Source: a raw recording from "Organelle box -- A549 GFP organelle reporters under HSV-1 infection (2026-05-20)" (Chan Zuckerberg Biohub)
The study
Live A549 human lung adenocarcinoma cells, each well carrying one GFP-tagged organelle marker, are left uninfected or given mCherry-tagged herpes simplex virus 1 (HSV-1) at MOI 3 and imaged on a spinning-disk confocal.

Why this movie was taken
It is one of 15 fields of infected well B3 with the LAMP1 marker; 9 fields of well A3 are the uninfected control. The collection pairs organelle reporters with label-free phase, viral and DNA signals; this field was not chosen for what it shows. Four panels of one field: top left, GFP-tagged LAMP1 (lysosome marker), a maximum projection that may not span the cells' whole depth; top right, phase reconstructed from brightfield, one plane; bottom left, the virus's mCherry, which fills infected cells, one plane; bottom right, Hoechst (DNA), one plane. Only 8 frames, at 0, 3, 6, 9, 12, 15, 18 and 21 h after virus was added; cells can move, divide or detach unseen between frames. Scale 0.349 µm per pixel. Fluorescence is reduced in size, with gamma 0.7 and fixed contrast; the brightest parts can saturate. There is no correction for bleaching, drift or focus. Fields of one well may overlap and are not independent replicates.

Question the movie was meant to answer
Do the LAMP1 signal, cell shape, viral mCherry and nuclear DNA signal change over 21 h after virus is added, and if so when and in which cells?

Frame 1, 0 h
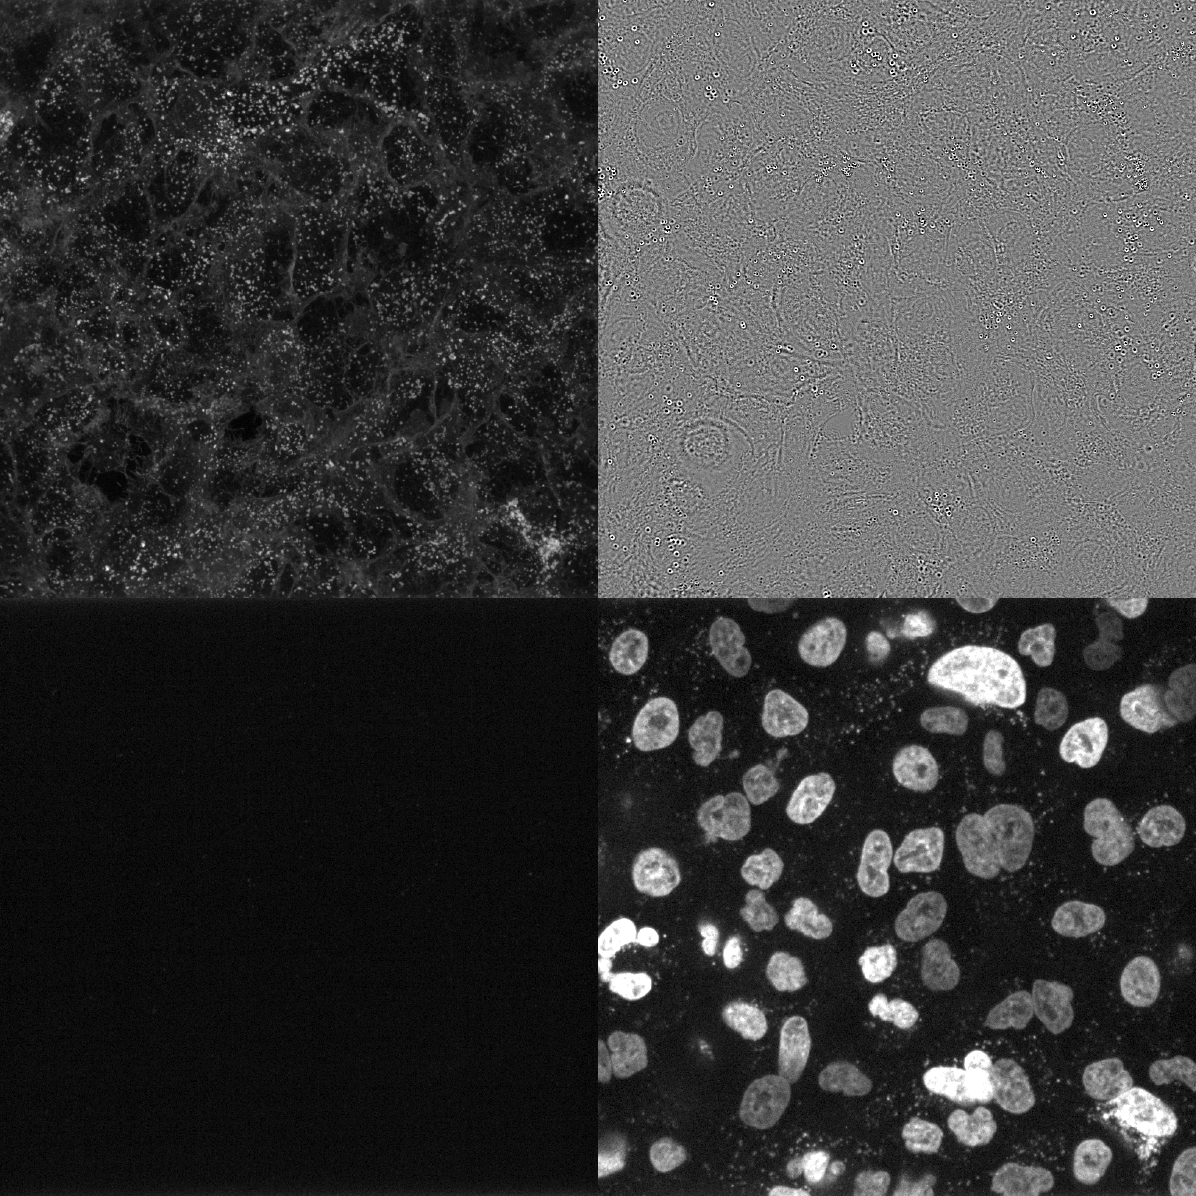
These A549 cells form a nearly confluent, flat epithelial sheet, and their lysosomes are intact and dispersed. GFP-LAMP1, a membrane glycoprotein of late endosomes and lysosomes, marks hundreds of separate puncta spread through the cytoplasm around dark nuclear areas. A fainter signal along cell edges and folds probably reflects LAMP1 at the plasma membrane, which overexpression can increase.

HSV-1 is known to fuse its envelope with a cell membrane, send its capsid along microtubules to a nuclear pore and release its DNA into the nucleus. Viral genes are then expressed in sequence, and replication compartments grow and push host chromatin outward. The experiment asks when this takeover reaches lysosomes, chromatin and cell shape. At MOI 3, Poisson statistics predict about 95% of cells receive at least one infectious particle, though timing should vary.

No cell yet shows viral mCherry, as expected before viral gene expression. Most nuclei keep textured chromatin with dark, probably nucleolar, holes. The population is already uneven: it includes a giant nucleus, lobed nuclei and several small, very bright or fragmented ones. These irregularities, including any dying cells, predate viral expression, so they cannot later be credited to infection. Faint cytoplasmic Hoechst specks could be dye trapped in acidic lysosomes, or mitochondrial DNA.

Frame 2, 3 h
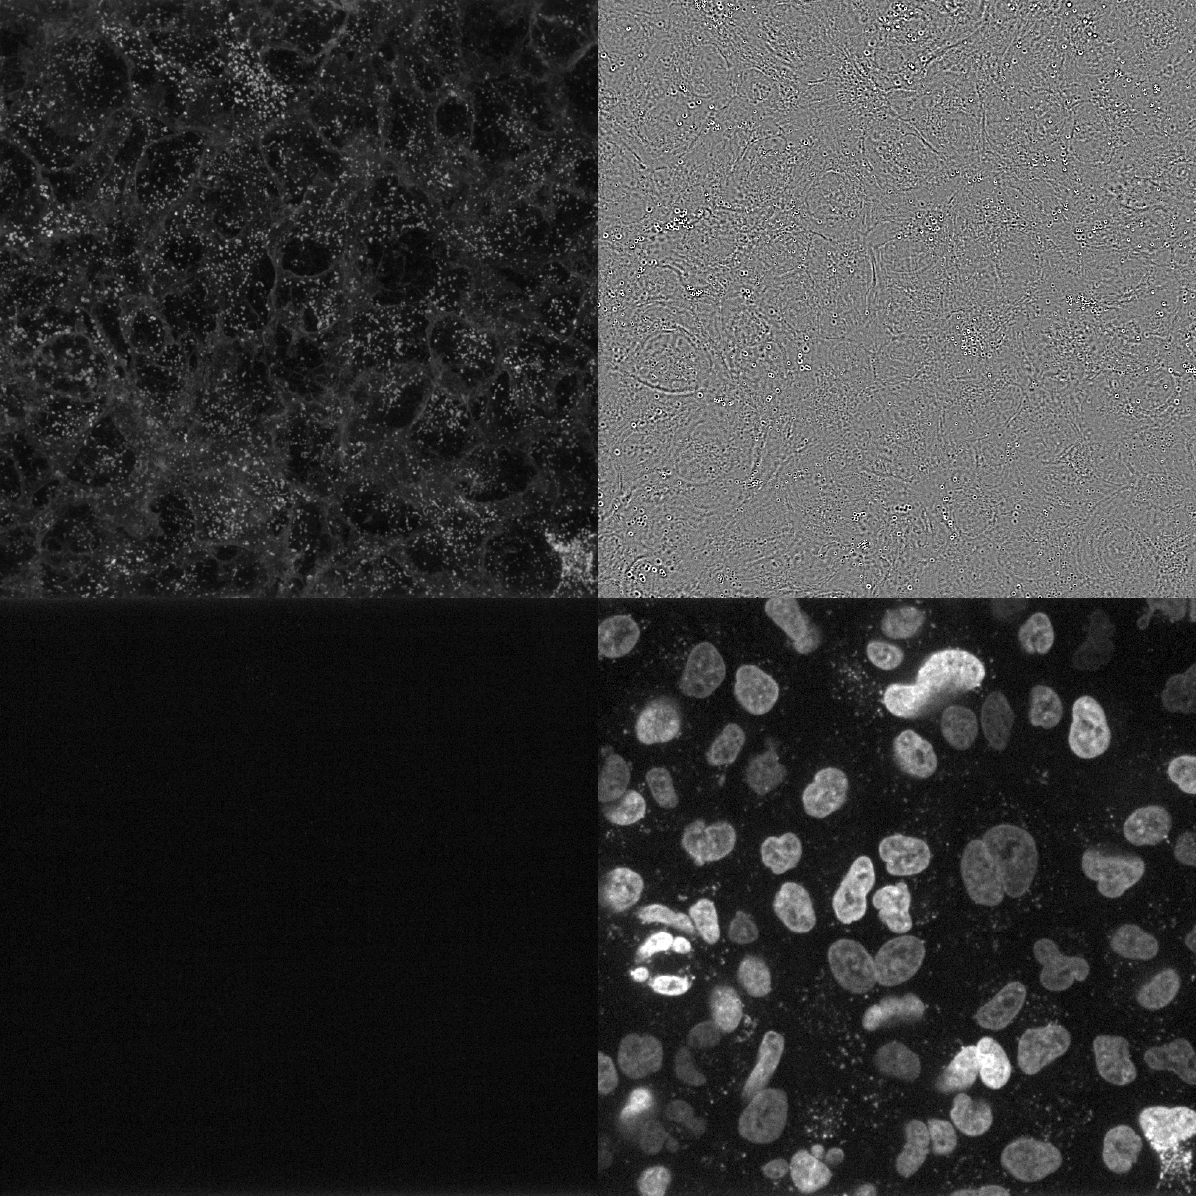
Three hours after virus was added, the sheet has rearranged but shows no clear sign of viral takeover. No cell has detectable viral mCherry, although HSV-1 immediate-early genes are typically active by now in other cells. The reporter probably lags because mCherry must be made, mature and accumulate, so this cannot tell entry from no entry.

Nuclei have shifted and reshaped, as expected of motile A549 cells; the giant nucleus is now bent and lobed. Most keep textured chromatin with nucleolar holes, without obvious chromatin pushed to the rim. The fragmented bright nuclei persist near one edge. Several nuclei are dimmer, but dye redistribution, bleaching or focus could explain that.

Lysosomes remain mostly dispersed. Beside the giant nucleus they have drawn into a tighter cluster, perhaps around the microtubule-organizing centre as the cell reshaped. Hoechst specks coincide with this cluster and with the LAMP1-rich cell at the corner, favouring dye held in lysosomes over the mitochondrial DNA considered earlier.

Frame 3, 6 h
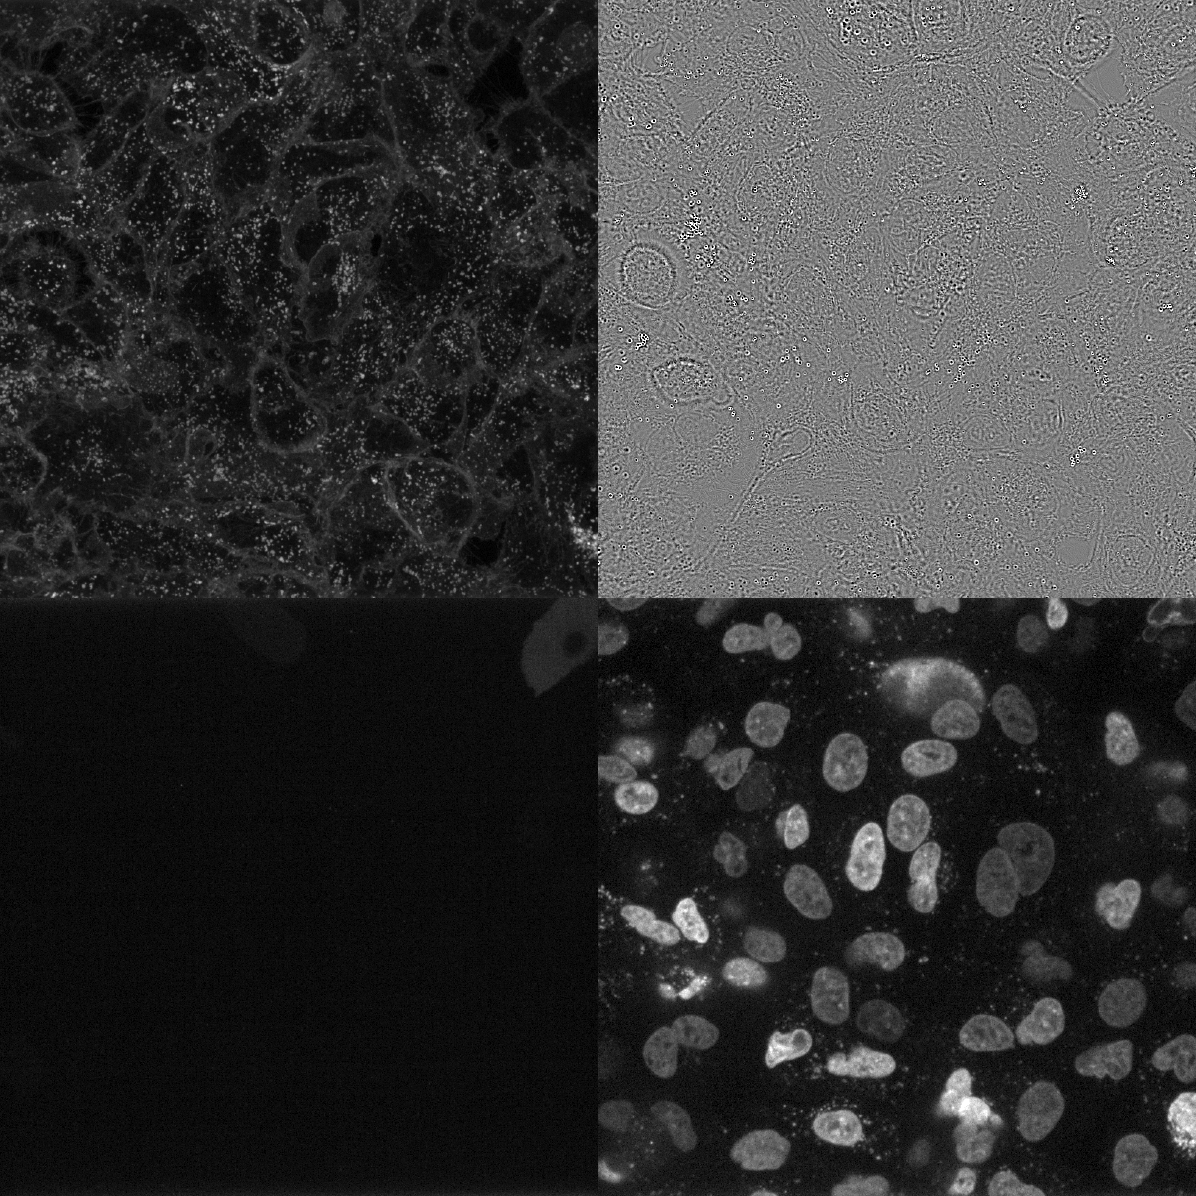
Viral gene expression has now become detectable, but only in a few cells. Between 3 and 6 h one cell at the corner of the sheet filled with viral mCherry around a dark rounded area, and a second cell on the same edge, roughly 75 µm away, shows a much fainter signal. The two are separated by dark cells, so they look like independent early infections. At MOI 3 most cells have probably taken up virus, and single-cell imaging elsewhere found mCherry onset spread over more than 3 h even at MOI 5 [PMC5671993]. This stagger therefore likely reflects genome dose, cell state and reporter accumulation rather than uninfected cells.

The sheet is also starting to loosen. Small smooth gaps, about 1% of the field, have opened between cells, some spanned by thin strands that are probably retraction fibres, and several cells have rounded, with LAMP1 tracing their edges. Many are mCherry-negative. Uninfected cells of the control well are closing gaps over the same hours, so ordinary contraction is a poor explanation; early viral cytoskeletal effects or stress from the inoculum remain possible. One rounded cell holds the previously fragmented nucleus, so its decline predates the reporter.

Most nuclei keep nucleolar holes, though their chromatin looks slightly smoother. The giant nucleus looks blurred, perhaps lifted from focus. LAMP1 puncta remain abundant and dispersed, so there is no evident lysosomal collapse.

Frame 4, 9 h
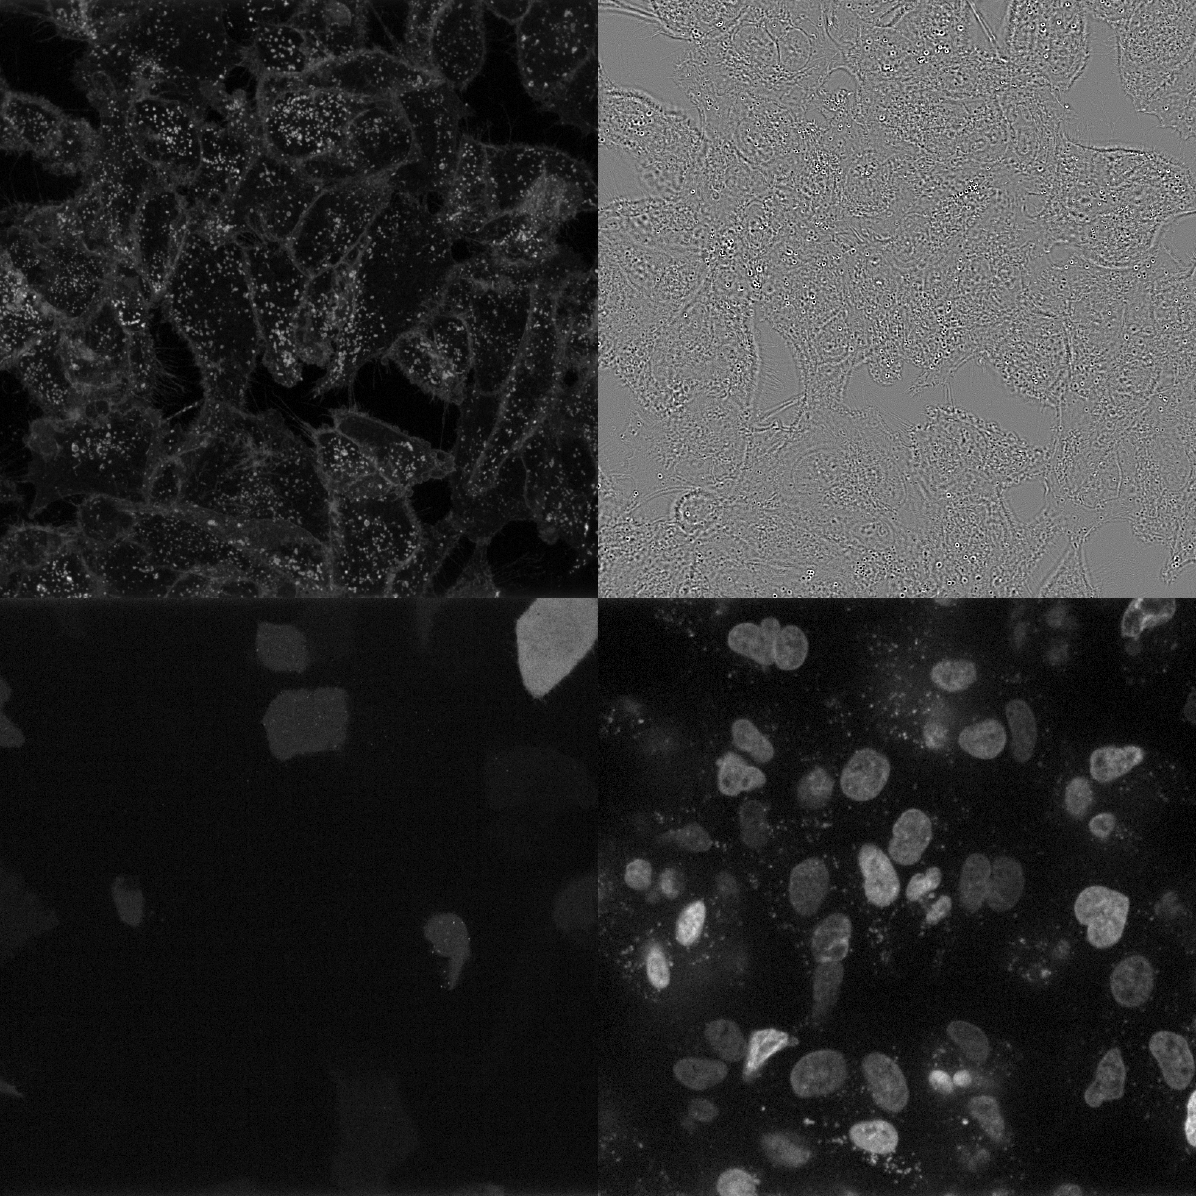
Viral gene expression is spreading through the population and rising steeply in the earliest cell. Viral mCherry in the corner cell has risen about fivefold since 6 h and now obscures its former dark area, while roughly ten scattered cells show weaker signal. This pattern fits staggered progression after the initial inoculum; spread from neighbours is less likely this early, but cannot be excluded. In the corner cell, Hoechst outlines a hollow, folded nucleus, perhaps chromatin pushed outward by replication compartments, although a hollow form was already present at 6 h.

Chromatin is changing more widely too. Few other nuclei are hollow, but most have become smoother, with weaker clumps and nucleolar holes: contrast inside the sharpest nuclei has fallen by about a fifth since 0 h, while uninfected nuclei keep theirs. Infection may be dispersing chromatin before the reporter shows, although some loss of focus contributes as cells lift.

The sheet has pulled apart further, with about a tenth of the field now bare. Cells have drawn into islands with sharp edges and fine, probably retraction, fibres. Many retracting cells lack detectable mCherry, yet uninfected sheets are still filling their gaps, so exposure to virus or inoculum is the likelier trigger than culture ageing.

LAMP1 puncta look denser in several weakly mCherry-positive cells, but those cells also look compact, so crowding could explain it. The brightest cell keeps dispersed puncta. The giant nucleus is now only a haze.

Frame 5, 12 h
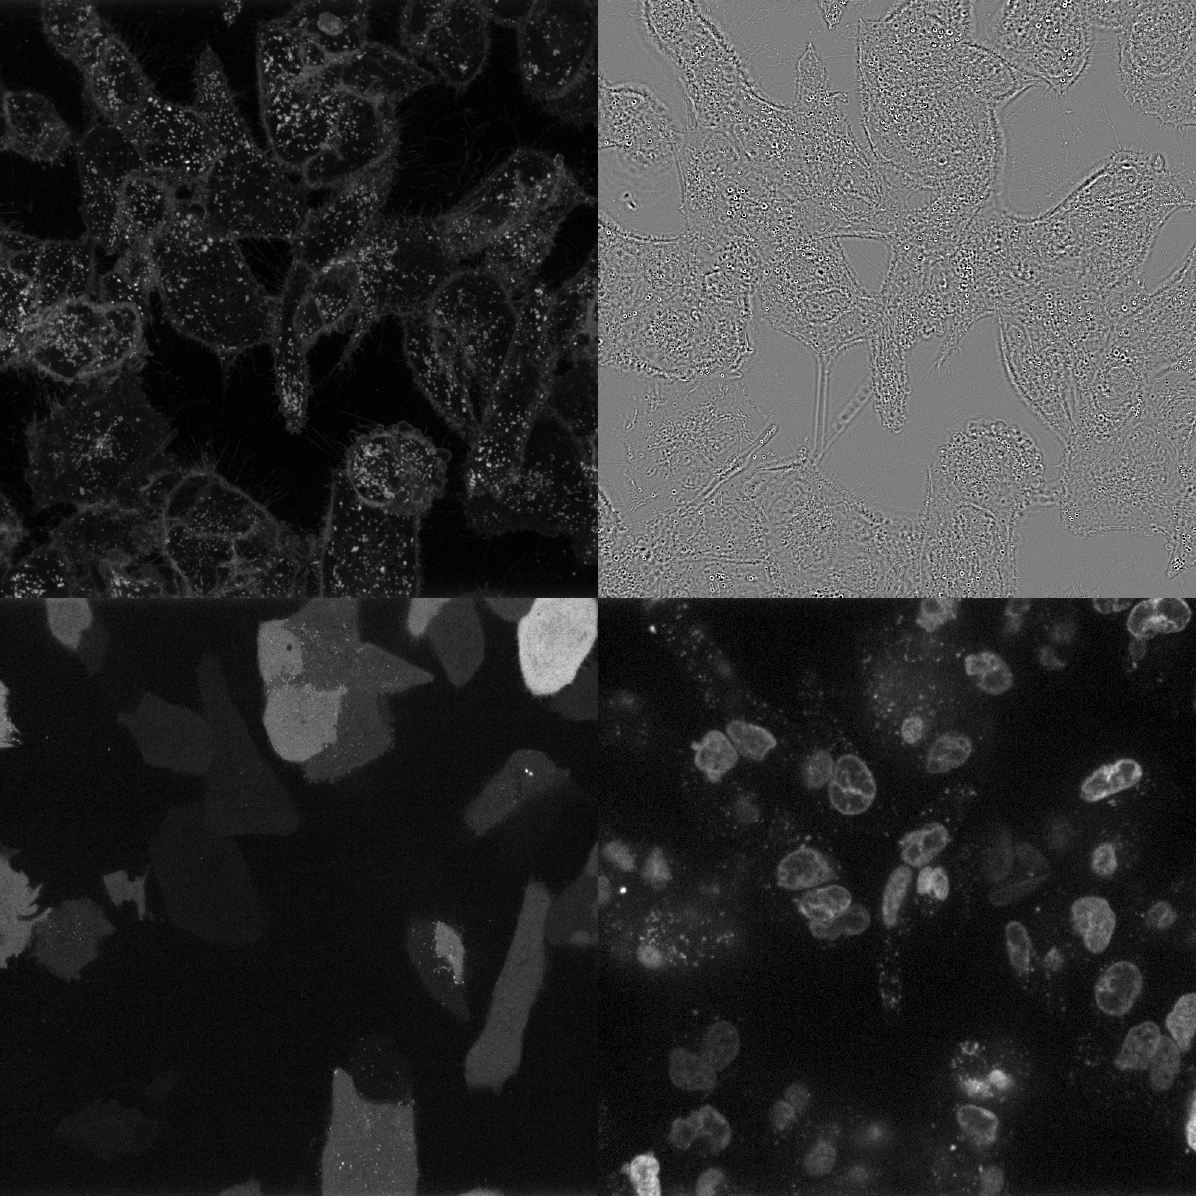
Infection has moved from scattered early cells to much of the field, and nuclei now show a matching change. More than twenty cells or cell parts carry viral mCherry at very different levels. The corner cell is brightest, and several neighbours that were weak or dark at 9 h have clearly risen, so staggered onset still fits best.

Many nuclei have changed from smooth to partitioned, and Hoechst now outlines a bright rim and internal strands around darker spaces. This resembles the chromatin displacement caused by growing HSV-1 replication compartments in other cells [PMC6832731], and uninfected nuclei of the same age do not show it. Some such nuclei lie in cells with faint or undetectable mCherry, so the reporter probably lags nuclear takeover, though viral DNA is not imaged directly.

Cells have retracted further into compact islands joined by long tethers, leaving about a quarter of the field bare. Near the lower edge a different cell from the early fragmented one has become round and blebbed. Its DNA, already two compact balls at 9 h, now lies in several bright pieces, which resembles apoptosis, with little mCherry.

LAMP1 puncta crowd together in contracted cells, but across the field they are becoming fewer, down by over 40% since 0 h, which uninfected fields do not show. One spread cell without detectable mCherry has gathered them centrally, so that clustering is not tied to the reporter. Bright mCherry specks in some cells could be lysosomal reporter or aggregates.

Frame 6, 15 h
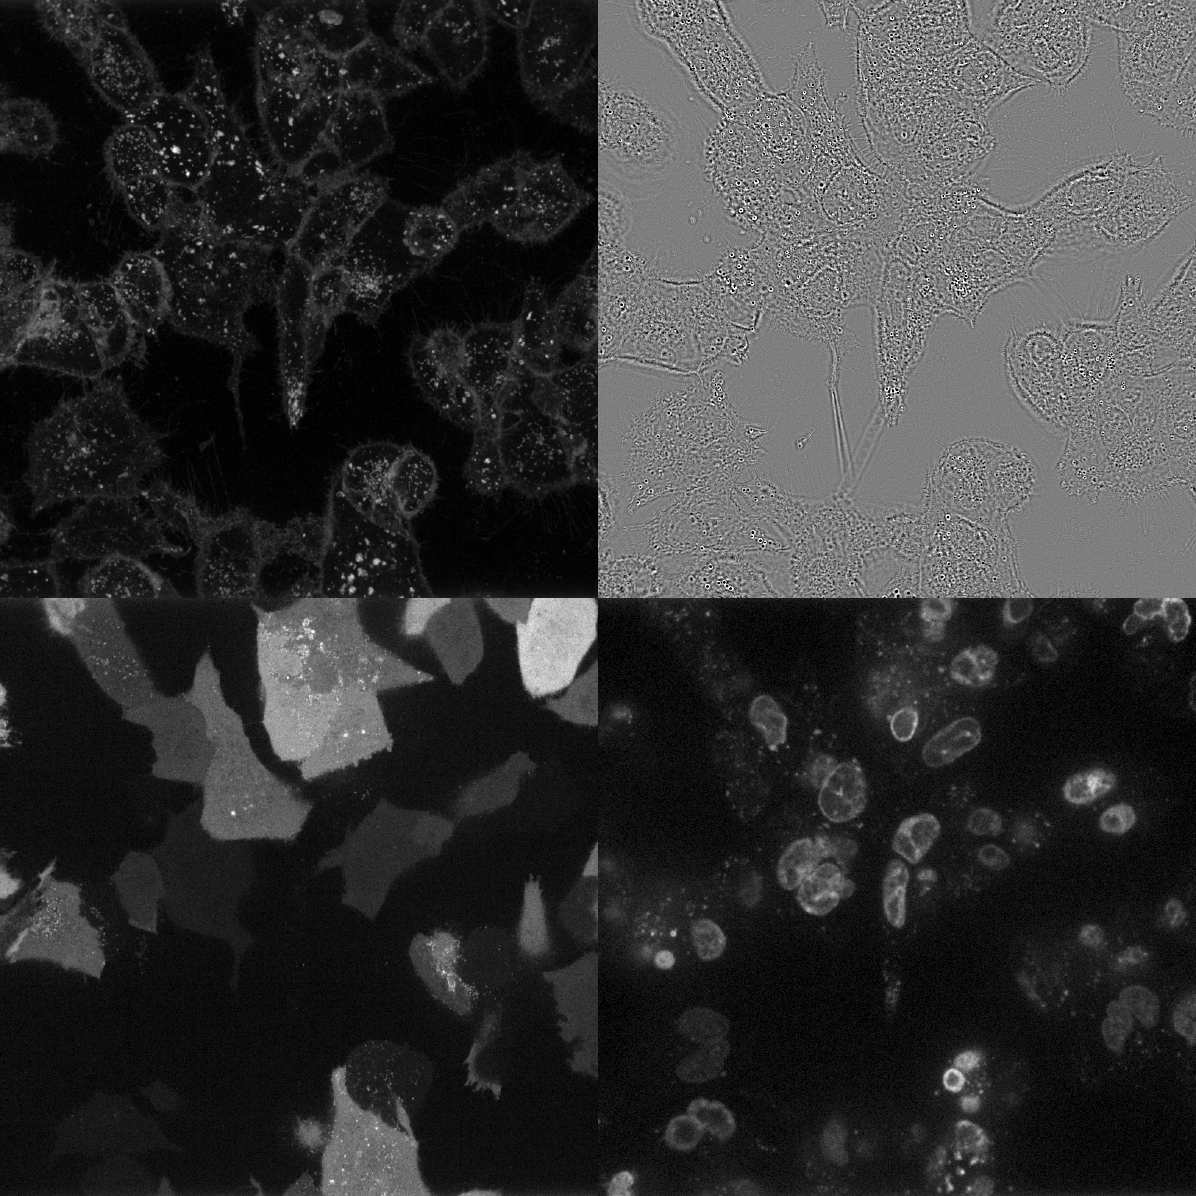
Viral gene expression is now catching up in cells that lagged, and lysosomes show a marked change of form. The long triangular cell and several members of the upper island have gained much mCherry since 12 h, and a spread cell near the middle has become weakly positive. The earliest cell has barely changed since 12 h although it is not at the display limit, so its reporter has reached a real plateau, while a few cells stay faint. Island members now look more alike in mCherry, but LAMP1 borders persist between them, so late accumulation fits better than fusion.

LAMP1 marks fewer bodies, and in some cells they are swollen and bright, most clearly the strongly mCherry-positive cell beneath the blebbed one with fragmented DNA. Enlarged bodies make up a larger share than at 0 h, whereas they become rarer in uninfected cells. Hoechst specks roughly match them, supporting dye-loaded lysosomes; lysosomal stress or fusion could reduce their number and enlarge the rest. Coarse mCherry grains and small rings have also multiplied, perhaps reporter delivered by autophagy or endocytosis, or aggregates; in the cell with the largest LAMP1 bodies, mCherry does not follow them.

More nuclei have hollow interiors with bright rims, consistent with expanding viral compartments. Cells keep retracting and rounding, though long tethers remain.

